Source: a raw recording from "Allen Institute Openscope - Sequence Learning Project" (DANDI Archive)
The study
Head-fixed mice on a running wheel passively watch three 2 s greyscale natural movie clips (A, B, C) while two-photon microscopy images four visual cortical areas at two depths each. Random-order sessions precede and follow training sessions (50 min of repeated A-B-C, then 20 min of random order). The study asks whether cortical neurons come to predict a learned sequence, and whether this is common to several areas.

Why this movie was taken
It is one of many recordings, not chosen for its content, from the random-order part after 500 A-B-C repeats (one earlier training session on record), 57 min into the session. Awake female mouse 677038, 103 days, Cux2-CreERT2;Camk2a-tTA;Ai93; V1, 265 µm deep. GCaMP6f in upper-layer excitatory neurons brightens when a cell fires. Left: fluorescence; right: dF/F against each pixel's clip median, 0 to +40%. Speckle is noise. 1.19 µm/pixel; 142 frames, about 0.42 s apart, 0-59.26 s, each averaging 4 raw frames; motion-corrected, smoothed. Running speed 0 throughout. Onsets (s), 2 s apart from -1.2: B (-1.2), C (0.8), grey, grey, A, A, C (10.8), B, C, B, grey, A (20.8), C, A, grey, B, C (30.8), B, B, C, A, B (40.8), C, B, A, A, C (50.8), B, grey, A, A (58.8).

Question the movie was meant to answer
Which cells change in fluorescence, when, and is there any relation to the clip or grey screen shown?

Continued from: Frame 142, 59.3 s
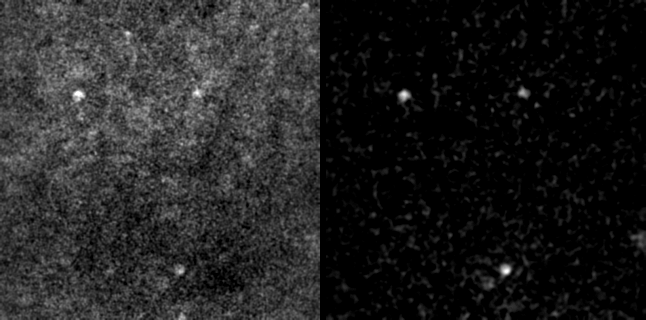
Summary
Excitatory neurons in upper V1 combine visual drive with local recurrent, inhibitory and feedback input. Spikes admit calcium, and GCaMP6f reports it with a decay of about a second after a burst. In this mouse line isolated single spikes are mostly missed in wide fields (PMC8060029), so the bright events here are probably bursts. The mouse sits still and the population fires sparsely, on average about two clearly active cells per frame and at most eight, with near-silent gaps (20.6–21.9, 52.5–53.0, 54.2 s). Activity passes between changing cells through clips and grey alike, but most cells join late in B. Two neurons fired in grey at 3.4–4.6 s, one of them again at 28.2–28.6 s. The branched neuron fired in bouts at 0.8–2.5, 10–17, 23–28 and 44–47 s. A right-edge neuron fired late in four successive As (26.1–26.5, 40.3, 48.3, 50.0 s). The background also brightens by about 3% in the middle of every B, equally in dim and bright tissue; other fields and another mouse show nearly the same absolute rise, so it is probably screen light reaching the detector, not firing or a focus change.

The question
The movie shows which cells change and when, and there is a relation to the stimulus, though it is weak in single cells. Patterns of active cells 1.2–2.4 s after onset were more alike between repeats of the same stimulus than between different ones; comparison with the other trials identified the stimulus in 20 of 29 trials, against about 7 by chance. B was clearest: more cells were active late in B (mean 6.0) than late in A, C or grey (4.0, 2.1, 3.2). The branched cell's upper-right neighbour fired in the last 0.5 s of five of nine Bs and in no other stimulus. The lower-left-edge neuron fired in six of nine Bs, once starting late in the preceding C. The lower-left-corner neuron followed the end of six of nine Bs, but also fired at 24.8–27.3 s in A and grey. The left-edge cells favoured B but also fired in C at 43.3 s and A at 49.2–50.0 s. The right-edge neuron fired late in four of eight As, with one weak signal in C. Each cell alone is only suggestive, because many cells were compared. The branched neuron's link to C is weak: it was absent from some Cs, and bouts spanned A, C and B. The A-onset repeat (57.2, 59.3 s) rests on two trials. Only one complete A-B-C occurred (38.8–44.8 s), so prediction cannot be tested here.

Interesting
First, the branched neuron's processes lit up with its soma but were lost while the soma stayed bright (0.8–1.7, 11.3–13.0, 23.5–24.8 s). Faster calcium clearance in thin dendrites is likely, or firing that became less bursty. No focus change was detected, though a small one cannot be excluded. I am moderately confident. Faster volumetric imaging with a structural marker would separate these.

Second, the right-edge neuron ignored the first three As, fired late in the next four after C, B or A alike, and missed the following one. Slow changes in excitability or brain state could gate a real response, or the run could be chance. Confidence is low to moderate. Its trace over all A trials in the session, with pupil size, would decide.

Third, the lower-left-corner neuron often signalled around B's end, whether C, B or grey followed. It could respond to late B content, to B's offset, or in anticipation; the variety of what followed favours the first two. Confidence is low to moderate. Truncating or extending B, and comparing the random blocks before and after training, would distinguish these.

